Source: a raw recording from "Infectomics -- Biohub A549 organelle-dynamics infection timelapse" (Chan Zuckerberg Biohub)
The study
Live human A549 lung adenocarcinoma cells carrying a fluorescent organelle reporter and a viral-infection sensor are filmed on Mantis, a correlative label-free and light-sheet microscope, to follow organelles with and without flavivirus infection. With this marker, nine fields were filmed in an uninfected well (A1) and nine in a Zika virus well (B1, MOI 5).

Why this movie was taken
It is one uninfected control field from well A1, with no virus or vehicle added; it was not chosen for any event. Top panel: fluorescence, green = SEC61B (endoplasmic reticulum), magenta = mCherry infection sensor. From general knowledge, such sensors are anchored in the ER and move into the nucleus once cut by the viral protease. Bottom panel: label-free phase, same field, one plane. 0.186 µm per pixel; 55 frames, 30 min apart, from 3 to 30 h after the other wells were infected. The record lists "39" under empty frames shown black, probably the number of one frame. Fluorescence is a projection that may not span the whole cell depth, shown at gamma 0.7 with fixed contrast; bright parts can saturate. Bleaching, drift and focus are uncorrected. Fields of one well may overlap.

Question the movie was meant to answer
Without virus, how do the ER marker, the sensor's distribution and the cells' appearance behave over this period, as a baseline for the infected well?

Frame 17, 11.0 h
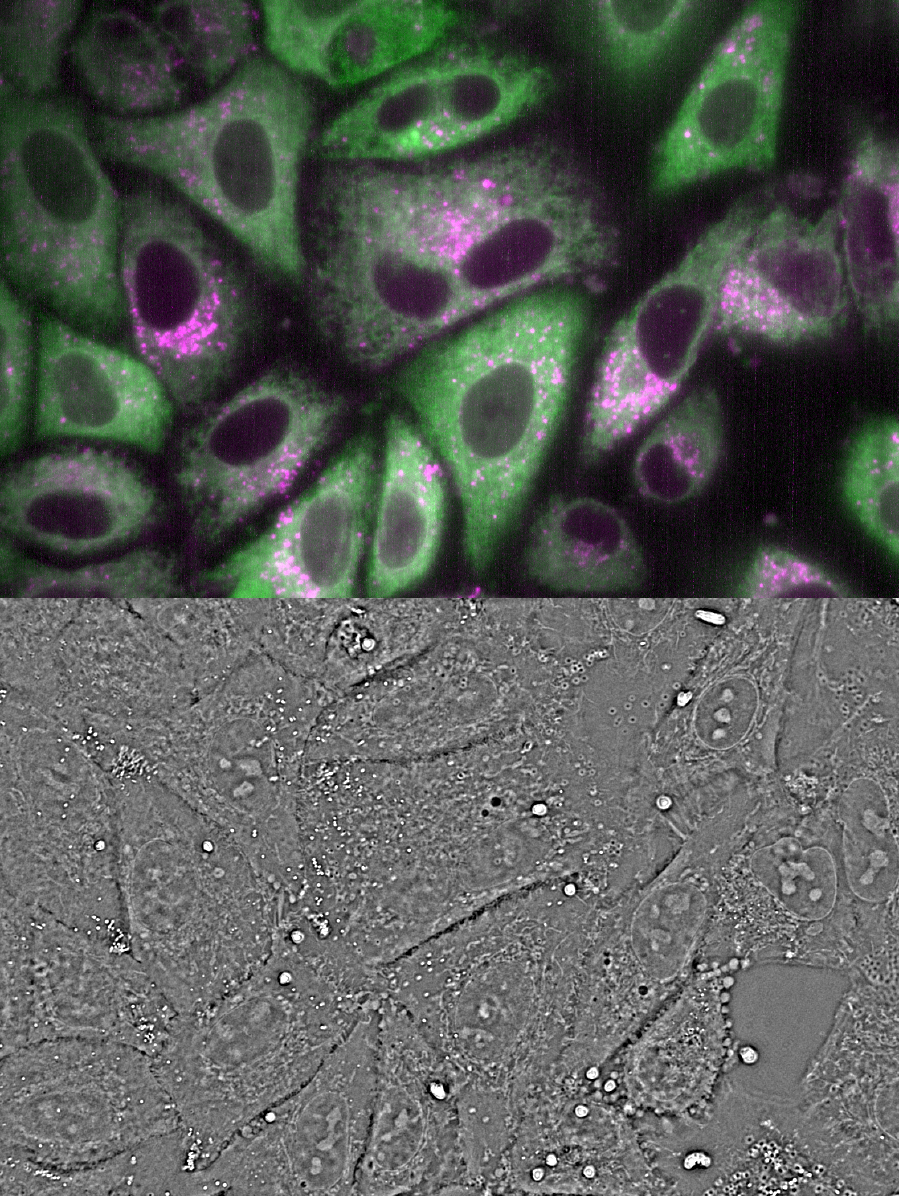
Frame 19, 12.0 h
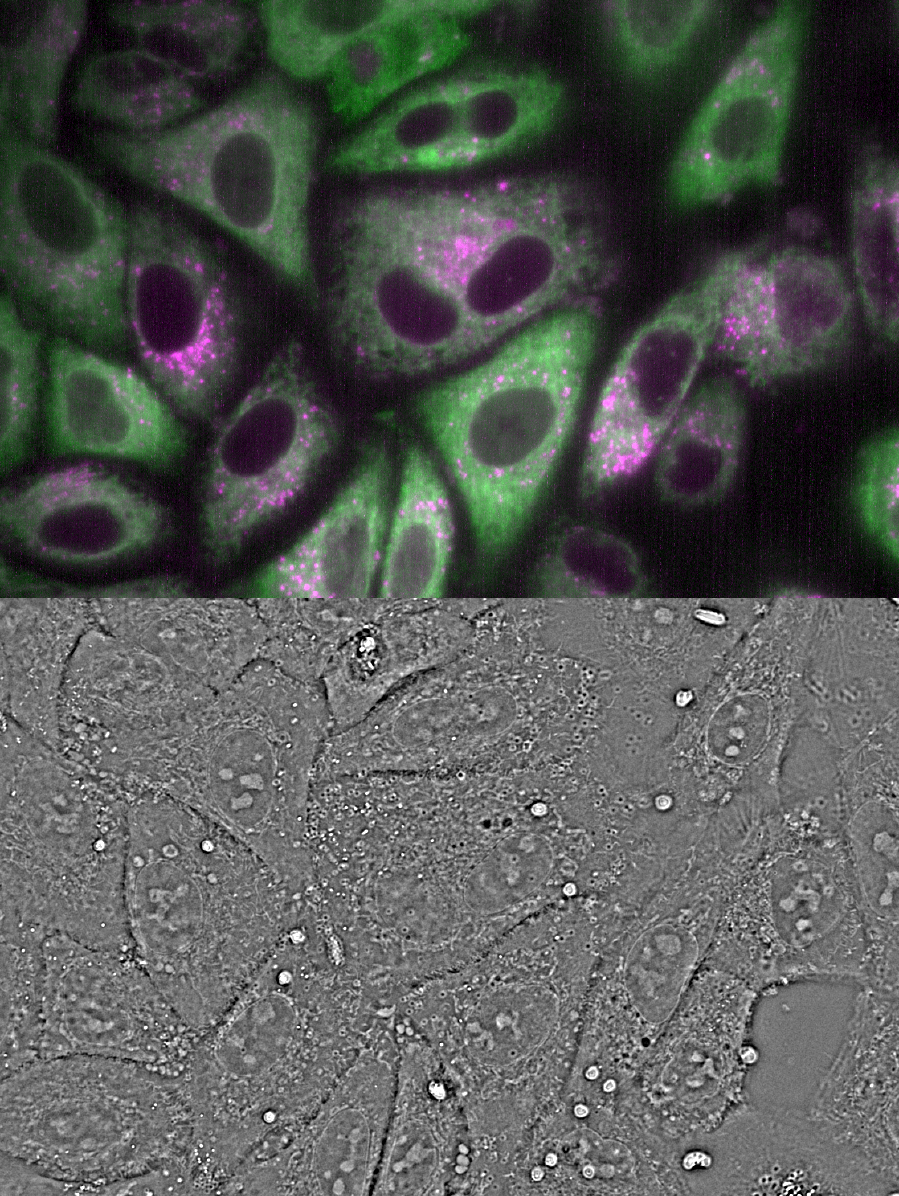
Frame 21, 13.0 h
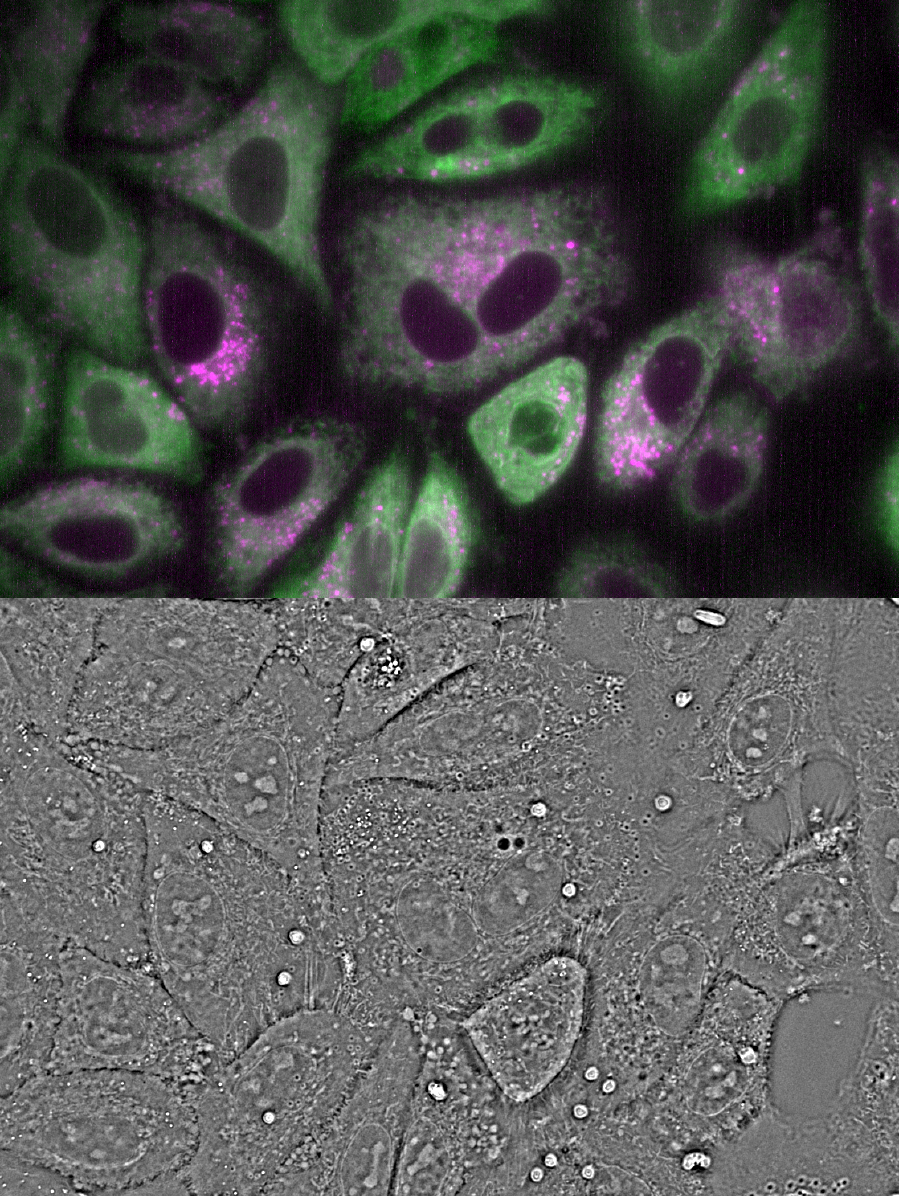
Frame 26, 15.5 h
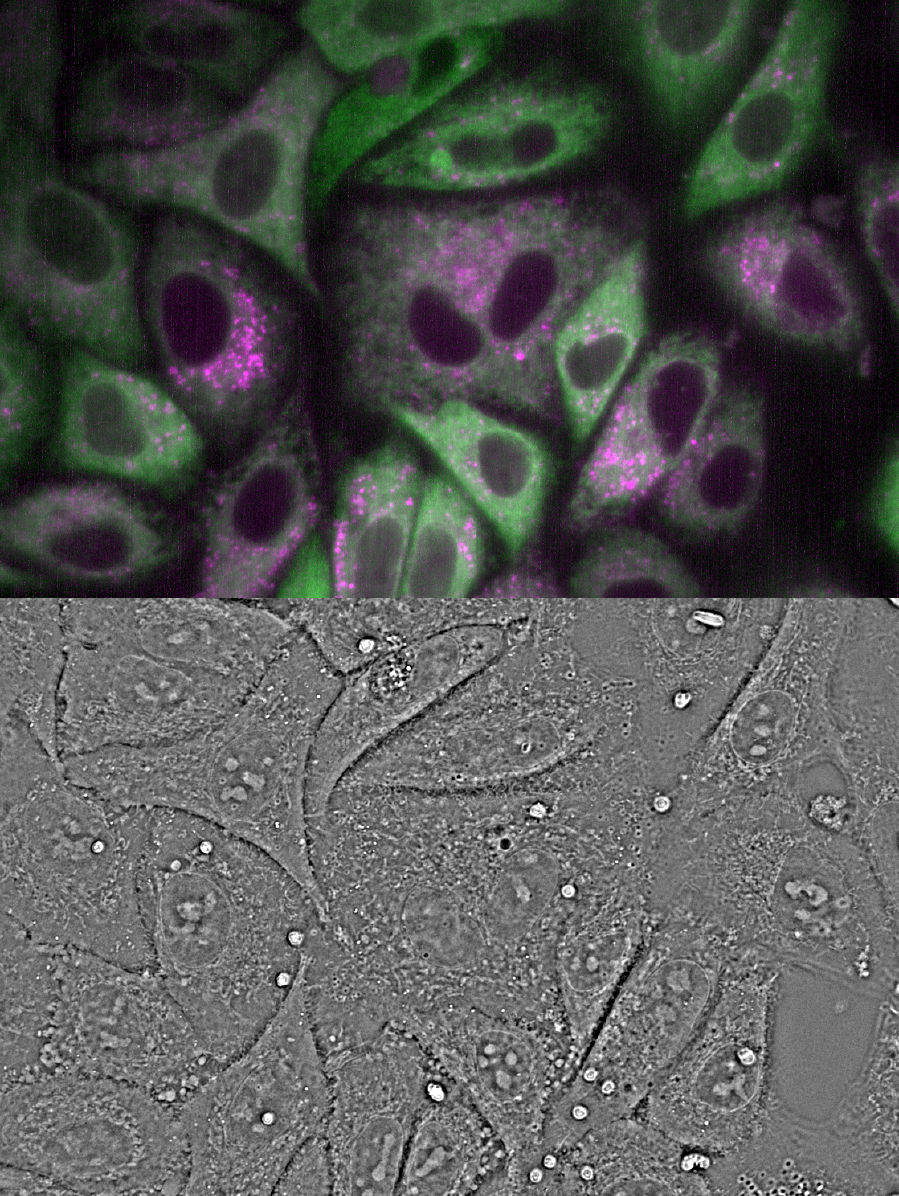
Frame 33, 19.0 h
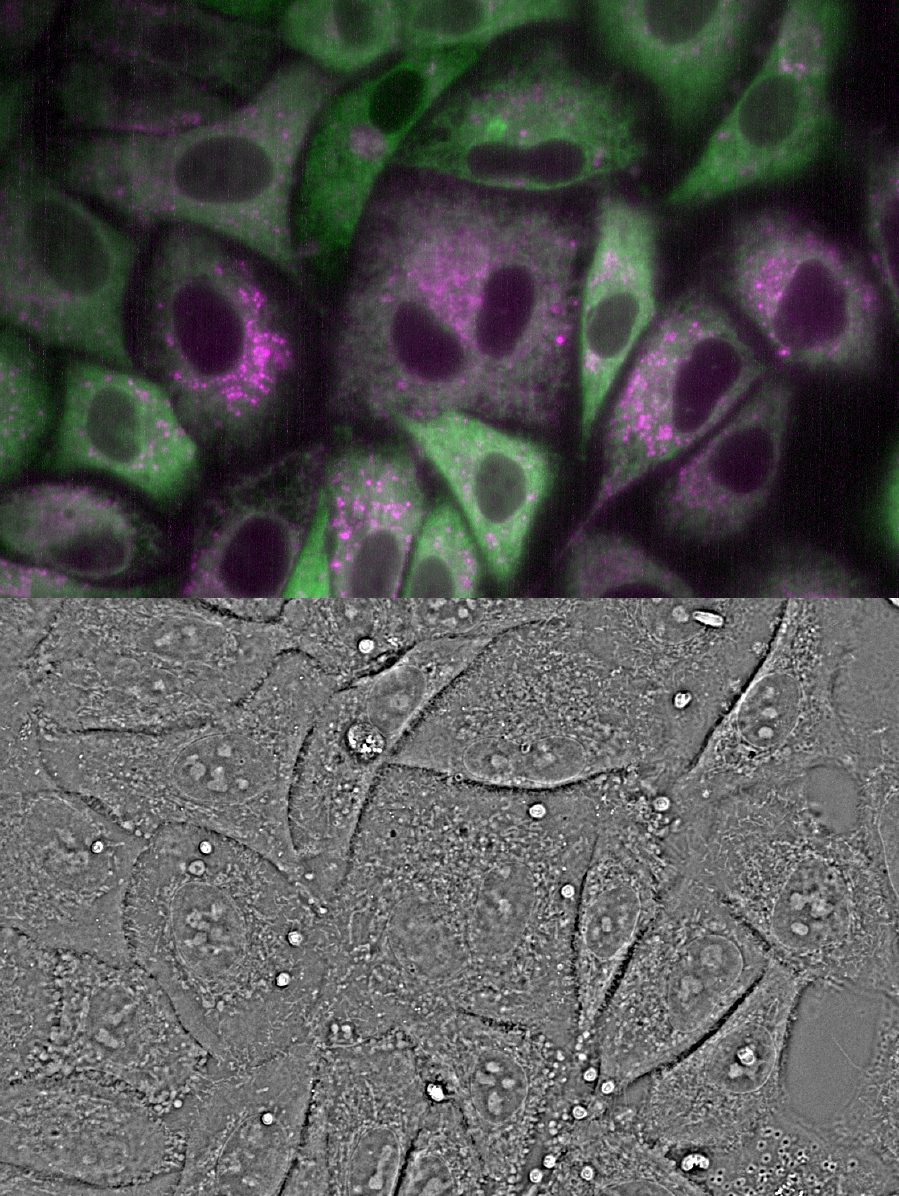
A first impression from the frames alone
Long-lived mCherry-positive, SEC61B-poor inclusion in a cell that itself has little mCherry. Seen: a rounded cell settles by about 10 h carrying a compact area of mCherry haze that matches a granular phase body. It travels with the host, passes behind the host nucleus, becomes more compact and is still present at 30 h. Because the host has little mCherry, the signal probably came from another cell. Established: mCherry resists acid and lysosomal proteases better than many green proteins. Inference: engulfed neighbour, entotic body or apoptotic remnant being digested over at least 20 h. This makes a natural pulse-chase of sensor degradation and a possible false positive for automated nuclear-sensor scoring.

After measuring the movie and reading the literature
A granular red body persists inside one cell
In one uninfected lung-cancer cell that makes little of the red sensor itself, a 6-7 µm granular body beside the nucleus stayed visible for 20 hours without its red signal fading; it may be the remains of another cell, but how it got there was not seen.

The tests that would settle this finding (depth sections, DNA, LAMP1 and caspase stains, an unlabelled control, a view of entry) are not in the record. What follows concerns one body in one cell.

Cultured cells sometimes take in dead neighbours, or are invaded by living ones, and digest them over many hours. The first reader proposed that a SEC61B-bright, sensor-poor A549 cell carries such a remnant. The body is real. From 10 h, when a rounded cell settles at the upper edge, to 30 h, a 6-7 µm cluster of phase granules coincides with a disc of mCherry, travels with one host and slides past its nucleus. It was measured in 40 of 41 frames. The host has its own smooth nucleus, dark in mCherry.

Measurement changes the description. Early red contrast is weak (0.9-1.3 of the ring until 11.5 h), then clear. SEC61B is excluded only until about 16.5 h; after 19 h it is 0.76-1.15 of the host. Red does not fade: 26-32 until 16.5 h, 61 at 19 h, then 45-66, with a dip near 23 h. Field-mean red was flat over the step, and the one control cell measured rose 12%. Green doubled too. Area did not shrink lastingly. So this is not a pulse-chase of degradation.

The movie is a projection that may miss part of the cell depth. It cannot invent a granular body also seen in the single-plane phase image, but it could produce the step, the loss of SEC61B exclusion, and an apparent position inside the cell. Frames 30 min apart could not hide the whole stay, but entry is not in view: only an out-of-plane rounded cell lies there earlier.

An engulfed cell remnant remains my best guess, about 65%, from texture, outline, low host mCherry and co-travel. A residual or autofluorescent body of the host, or debris above or below it, is not excluded. None of 5 other movies showed an equivalent, but the search was weak: the detector linked the known body in 9 of 20 even frames. One possible uptake of a fragment was seen in another field, and two SEC61B-poor bodies lacked the granular red disc.

Persistent debris is known: in A431 and MCF7 the last entosis stage exceeds 24 h and the host flattens again (PMC5624876). The record says nothing of it. A simple red-over-surround rule picked the body at frame 52, but picked other objects in uninfected fields too. It is an ordinary caution rather than a discovery.

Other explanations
(a) Host autophagic/residual body or autofluorescent lipofuscin-like material, 18%. For: both colours rise together with a nearly constant ratio; granular. Against: one large body present as the cell settles; host has little mCherry to accumulate. No unlabelled control.
(b) Remnant or debris above or below the host, 11%. For: projection, and SEC61B no longer excluded after 19 h, as expected if host cytoplasm overlaps. Against: early SEC61B void around it; it keeps with the host for 20 h over about 29 µm.
(c) Host's second nucleus or micronucleus, 4%. Against: dense granules, no smooth envelope or nucleolus as in the true nucleus, which stays mCherry-dark. No DNA stain.
(d) Optical artefact or bleed-through, 2%. Against: a sharp disc that moves with the host and leaves the fixed bead; two other SEC61B-poor bodies lack it.

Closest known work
NEAREST, passages read: PMC5624876, entosis in adherent A431 and MCF7 monolayers, stages of about 1, 7, 3, 3 and >24 h; the vacuole is reduced at stage V, and the host finally flattens with debris still visible. Same: rounded host then flattens; debris persists for about a day. Differs: A549, entry and identity not seen here, two reporters. Left as new: only one two-colour brightness time course with a step, cause unknown.
PMC7822940 (passages read): entotic vacuoles acidify as inner cells die, followed with acid-stable Keima in MCF10A and others. No pH reading here.
PMC9640912 (passages read): ER-anchored, protease-released nuclear reporter; related sensor; engulfed bodies as false positives not mentioned in the passages read.
Not opened, abstracts only: PMC6695441 and PMC7864402 (non-professional phagocytosis in cultured normal tissue cells); PMC5505699 (mitotic entosis constitutive in some cancer lines); PMC3931630 (mCherry tags in lysosomes).

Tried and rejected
Neighbouring view of entry: three other A1 fields gave no credible overlap, the best shifts being zero (fixed dust) or small-edge matches no higher than 0.14. Bleaching or gain as cause of the step: field red flat. Overlying host cytoplasm as sole cause: host ring red was only 14-19 while the body gained about 30, so it cannot supply the red, though it may supply part of the green. Detector tracks in A1_001002 were fixed crystals and ordinary granules. Pulse-chase of degradation: not supported, no decay. Dying cell in B1_002001: beside a host, not shown engulfed.

